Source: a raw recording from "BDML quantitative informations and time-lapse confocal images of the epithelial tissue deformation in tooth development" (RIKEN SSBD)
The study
The project concerns deformation of the epithelium during mouse tooth development. The collection has three short, high-magnification recordings of living embryonic molar tooth germs ex vivo, inferred to compare cell motility in dental lamina, enamel knot and growing epithelial apex. Each is a different region, not a replicate, and none is a control.

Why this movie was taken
It is inferred to be the enamel knot recording, from the internal label "EK". Top, green: YFP fluorescence, inferred to be YFP-actin in a random subset of cells, showing their outlines; dark areas can hold unlabelled cells. Bottom, grey: transmitted light of the same field at the same time. One confocal plane, 100x oil objective; each panel is 42.5 x 17.7 µm (0.083 µm per pixel). 75 frames, 1.31 s apart, 0 to 97.7 s, each the mean of 4 consecutive scans, lightly smoothed, so faster changes are blurred. No stimulus, drug or bleach pulse is recorded. Stage, time in culture and orientation are unknown. Drift, focus change and bleaching are uncorrected: whole-field shifts or dimming need not be biological. Brightness cannot be compared between recordings.

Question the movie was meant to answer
Do labelled cells in this region change shape, outline or position over about 100 s, and if so, where and how?

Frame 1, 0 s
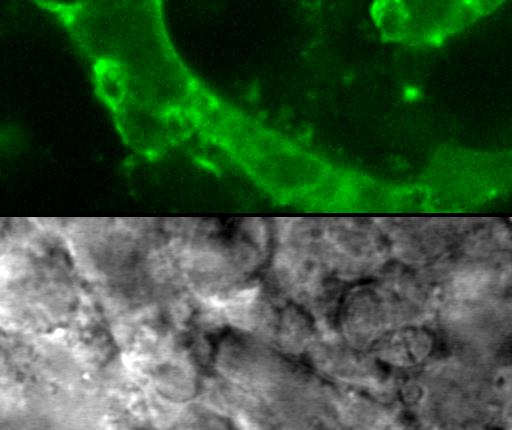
The enamel knot is a cluster of epithelial cells in the embryonic molar that, from other work, largely stops dividing, secretes signals such as Shh and FGFs that drive growth of the flanking epithelium, and is later partly removed by apoptosis. Its cells can still move and change shape: actin polymerizing under the membrane pushes out protrusions, while actomyosin tension and cadherin junctions hold or shorten contacts. This recording asks whether such remodelling is visible within 100 s.

Here a few cells carrying the presumed YFP-actin lie among unlabelled neighbours, which transmitted light shows filling the dark spaces. The labelled cells are elongated, about 5–7 µm across, and fit around those neighbours. Actin is concentrated along the cortex and in patches where labelled cells meet; a dimmer oval in the central cell is probably its nucleus. The left cell tapers to a blunt end with actin-rich spots and faint, thin extensions, suggesting a protrusive margin. On its flank, actin rings a dark core in a structure 2–4 µm across, possibly a large endocytic vacuole, a membrane fold or a neighbour's process pressed into it. Small isolated actin patches beside the central cell could be protrusions cut by the plane, or cell fragments. One frame cannot show which of these are moving.

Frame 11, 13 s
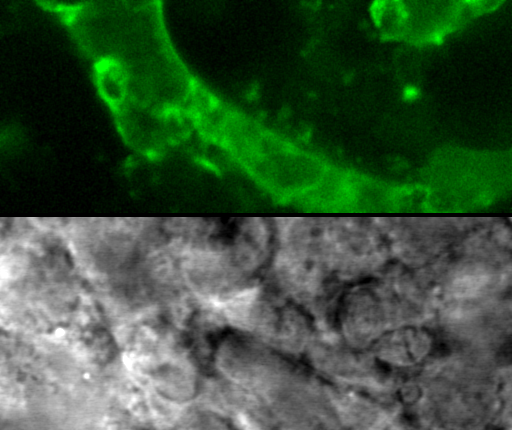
The labelled cells hold their shapes and contacts over these 13 s. Their outlines, the central cell's nucleus and the ringed structure on the left cell's flank stay in place to within about a tenth of a micrometre. The blunt end of the left cell and its thin extensions do not clearly advance or retract, so the protrusive margin suggested earlier is not supported yet. Fast lamellipodia in other cells move several micrometres per minute and would probably have shown here.

Actin can still turn over within a stable cortex, with subunits exchanging while tension and adhesion balance. The clear local change is in the cell farthest right, where a compact actin spot at the lower margin shifts about 0.8 µm along the edge, mostly after 9 s, while spreading into a dim, diffuse patch. Filaments are probably dispersing or being carried along the cortex as they disassemble; a structure sliding out of the plane could look similar. The ring's persistence argues against a very brief ruffle, but does not separate a vacuole from a pressed-in neighbour. The unlabelled neighbours also keep their arrangement in transmitted light.

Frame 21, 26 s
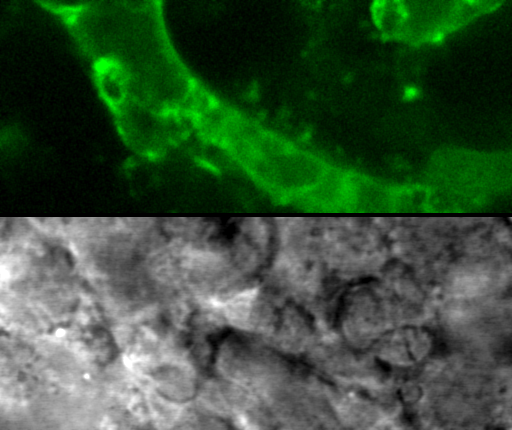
The labelled cells keep their outlines and contacts through 26 s, so cortical tension and adhesion still look balanced at the scale of whole cells. The central cell's nucleus stays in place, and the left cell's blunt end and thin extensions show no net advance.

The actin ring on the left cell's flank also holds. Its dark core stays about 1.2 by 1.4 µm and keeps its distance from the thick actin cap, so over this interval nothing suggests a pocket closing or a fold sweeping through the plane. In the cell farthest right, the spot that was dispersing by 13 s has gone as a compact structure by about 20 s, leaving only diffuse signal near the margin. That favours disassembly or loss from the plane over a stable adhesion.

The isolated actin spot beneath the upper right cell persists but has lost about a sixth of its signal since the start, while the central cell has not dimmed. Bleaching alone is therefore unlikely, and the spot is probably losing actin or slipping slightly out of the plane; a stable protrusion or a fragment both remain possible. The unlabelled neighbours show no clear rearrangement.

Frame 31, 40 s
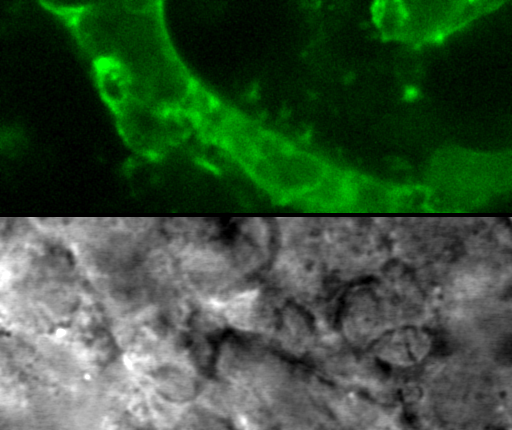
The labelled cells still keep their contacts and overall shape at 40 s. The central cell's nucleus and the left cell's blunt, actin-spotted end have moved no more than about a tenth of a micrometre, so there is no sign of cells migrating or exchanging neighbours.

Local actin remodelling is visible at the ring on the left cell's flank. A small actin spot sharpens at the upper edge of the dark core from about 33 s and the ring becomes less regular, while its outer wall weakens. The core itself has not shrunk, so actin is being redistributed around a persisting space, or a fold is tilting through the plane. At the far end of the same cell, the actin-rich corner has moved inward by about 0.3 µm since the start. Unlabelled tissue beside that flank has shifted the same way by 0.1–0.2 µm, so part of the movement is probably shared with the tissue.

Beneath the upper right cell, a small actin spot begins to stand out at the lower margin from about 30 s, perhaps at the base of a fine process. The isolated spot farther out stays in place but continues to dim.

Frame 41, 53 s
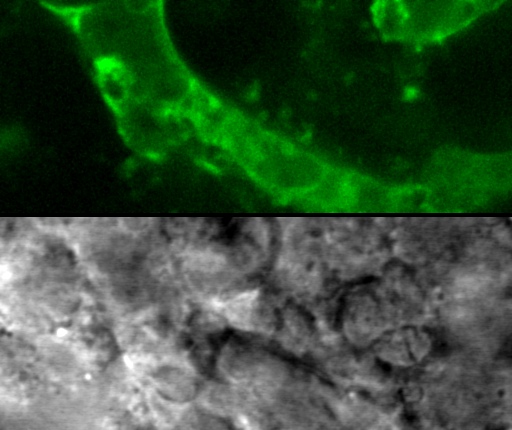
The left cell's outer flank keeps moving inward through 53 s, while its opposite margin and the central cell's nucleus barely move. The actin-rich corner has now shifted about 0.5 µm since the start and the cortex around the ring about 0.2 µm. Unlabelled tissue outside the flank has moved about 0.2 µm in the same direction, so the cell is probably being deformed together with its surroundings, by contraction, by push from the neighbouring tissue or by uneven settling of the specimen. The corner's larger shift leaves room for local cortical tension. All cell contacts hold.

The ring on the left cell's flank keeps a core of undiminished size. Its outer wall continues to lose signal while the small spot at the core's upper edge persists, so actin thins on one side without the pocket closing; tilt out of the plane could do the same.

Beneath the upper right cell, the small actin spot strengthens and moves about 0.2 µm outward, sitting just beyond the margin by about 47 s and then pausing. Actin is probably accumulating in a fine process or swelling there. The isolated spot farther out remains in place, but has lost about a third of its initial signal.

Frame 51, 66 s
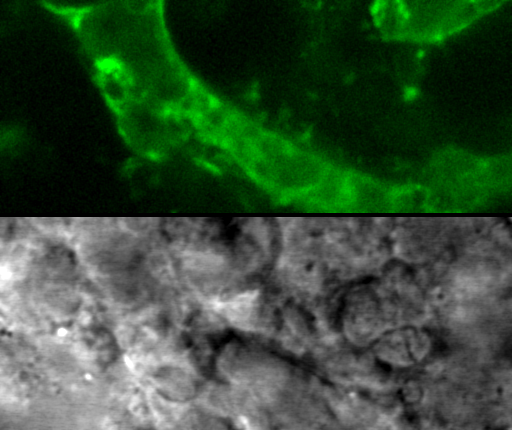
The labelled cells still hold their contacts and positions at 66 s, but the cell at upper right now gives the clearest hint of protrusive activity. A small actin spot that sat against its lower margin lies about half a micrometre farther out, with most of the shift in the last few seconds, and the margin behind it looks smoother. Faint signal runs from this spot toward the isolated actin spot, which stays put. Both may therefore belong to one thin protrusion, partly in the plane, with actin moving or assembling along it; a detached fragment is still possible.

The cell farthest right also begins to gather actin. From about 57 s a diffuse patch appears just inside its upper margin and becomes more distinct by 66 s, which could be cortical assembly, an internal actin-coated structure or cortex entering the plane.

The ring on the left cell's flank keeps an open core of unchanged size while its outer wall goes on losing actin signal, and inward movement of that cell's corner has slowed. The central nucleus is slightly less sharply outlined on the side toward the cell farthest right, so a small focus change may contribute to the dimming.

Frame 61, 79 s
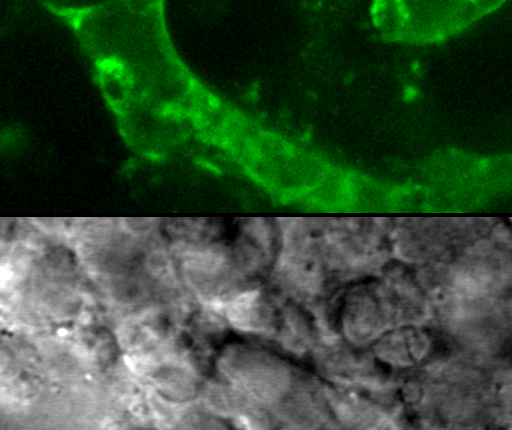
The upper right cell's neighbourhood now shows the clearest directed movement so far. The small actin spot beyond its margin travels about 1.1 µm farther out, mostly after 70 s, closing part of the gap to the isolated spot, which stays fixed. Nearby cortex and unlabelled tissue hold still, so drift cannot explain this. The speed, roughly 0.1 µm/s, is about 6 µm/min, slightly above the 1–5 µm/min reported for actin retrograde flow along protrusions in cultured cells [PMC2518865]. The spot could be an actin-rich swelling carried along a thin process, by flow, myosin or actin assembly, or a fragment being moved. A tilting process crossing the plane could look similar. The link to either cell body is too faint to tell advance from flow toward another cell.

The ring on the left cell's flank keeps an open core, but its outer wall is now only about half as bright as at the start. Since the central cell has not dimmed, this is local loss of actin or movement of the wall out of the plane. In the cell farthest right, the patch inside the upper margin persists and a second small spot appears faintly on the edge. Cell bodies, contacts and the central nucleus remain in place, so the fastest movement here is of a fine actin structure.

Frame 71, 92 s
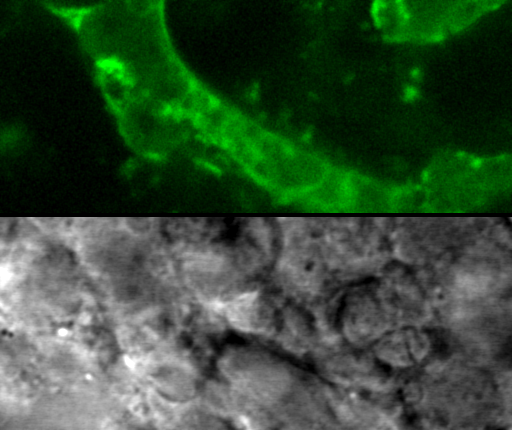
The cell farthest right now builds up actin locally along its margin. Beside its contact with the central cell, a new actin spot appears faintly at about 86 s and strengthens steadily through 92 s, and the adjacent edge becomes better defined. Another spot on the same cell's upper margin also brightens, while the one just inside the edge shifts about half a micrometre toward the central cell. The margin spot meanwhile moves about 0.6 µm the opposite way, so the two converge. Local actin assembly or cortical flow, perhaps starting a small protrusion, reinforcing an adhesion or contracting that stretch of cortex, would explain this. So would this thin margin tilting into the plane, but opposite movements of nearby spots are hard to explain by drift.

Below the upper right cell, the moving spot advances only about another 0.4 µm toward the fixed one. It has slowed to about a third of its earlier speed, and the two have not merged. On the left cell's flank, the ring's core stays open and unchanged in size while its walls fade a little more. Cell bodies and contacts still hold.

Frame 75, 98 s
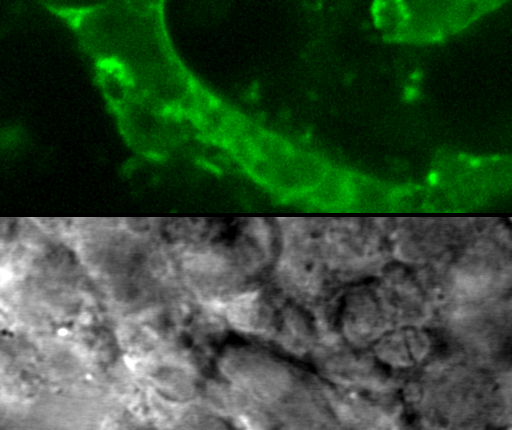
The cell farthest right gathers actin into a compact focus that moves inward. The spot beside its contact with the central cell brightens and rounds up, mostly after 92 s, while shifting about 0.6 µm toward its own cell body at a rate near 0.1 µm/s. The small actin points bridging toward the central cell stay fixed, so drift cannot explain this. Myosin-driven contraction or retrograde cortical flow, perhaps folding back a small ruffle or protrusion, is probable, although the speed is slightly above the 1–5 µm/min reported for actin flow along protrusions in cultured cells [PMC2518865]. An actin-coated endocytic patch or a tilting fold remains possible. The inward course weakens the suggestion at 92 s of a starting protrusion.

Below the upper right cell, the travelling spot is still advancing. It covers about another 0.3 µm at roughly 0.06 µm/s, somewhat faster than over the preceding interval, and almost touches the fixed spot without visibly merging. The left cell's ring keeps an open core within dim walls.

Through the recording's end, cell bodies and contacts hold while small actin structures move, so this plane shows local cortical activity without visible cell migration or neighbour exchange.

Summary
Enamel knot cells, from other work, signal to flanking epithelium while remaining joined. Each cell's actin cortex can be remodelled locally without moving the cell, provided tension and adhesion balance. That is what the presumed YFP-actin cells show here. Cell bodies and contacts persist from 0 to 98 s, while the fastest activity is confined to small actin structures. At the start, a spot on the margin of the cell farthest right shifts about 0.8 µm and disperses by about 20 s. The ring on the left cell's flank keeps an open core of about 1.2 by 1.4 µm throughout, while its outer wall loses about half its signal. That cell's upper actin-rich corner draws inward by roughly 0.6 µm, mostly by 53 s, as tissue outside the flank moves the same way. Beneath the upper right cell, an actin spot stands out at the margin from about 30 s, leaves it after about 60 s, travels about 2 µm toward a fixed spot, and is still closing on it at 98 s; the fixed spot loses more than a third of its signal by 66 s. The cell farthest right gathers actin again from about 57 s, and from about 86 s forms a compact focus that moves inward. Actin assembly and myosin tension are probable drivers, but neither was tested.

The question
Partly answered. Labelled cells do not visibly migrate or exchange neighbours: contacts persist between 0 and 98 s. Outlines change locally, by about a micrometre or less. The left cell's corner and flank move inward (0 versus 53 s) while its opposite margin stays put, and the margin of the cell farthest right is reshaped (79 versus 98 s). The clearest movement is the actin spot beneath the upper right cell (53, 79 and 98 s), whose stationary partner argues against drift. One plane cannot separate some changes, including the fading of the ring's wall and of the fixed spot, from tilting or focus shift; the central cell does not dim, so bleaching alone does not explain them. Slower migration would be missed: in the earlier initiation knot of the molar, migrating cells were tracked over hours [PMC8126415]. The regional identity is inferred.

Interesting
1. The travelling spot may be cargo or an actin swelling on a thin process linking cells. Movement is fairly certain; the process is not. Its peak speed, about 0.1 µm/s, is slightly above the 1–5 µm/min reported for actin flow along protrusions in cultured cells [PMC2518865]. Fast z-stacks with a membrane marker, then myosin or Arp2/3 inhibition, would test this.

2. The flank ring keeps its core while its outer wall fades. It could be a macropinosome losing its actin coat, a fold leaving the plane or an engulfed neighbour's process; confidence in any one is low. Extracellular dextran would fill a newly formed macropinosome or an open fold, z-stacks would show whether it is closed, and a second-colour mosaic would reveal a neighbour's process.

3. The left cell's flank moves inward, and granules in the adjacent unlabelled tissue shift the same way by about 0.3 µm, although structures at right stay fixed. It may be slow tissue strain transmitted through contacts, with low to moderate confidence, since uneven specimen settling could do the same. Longer volumetric tracking, with laser cuts of junctions, would test for tension.

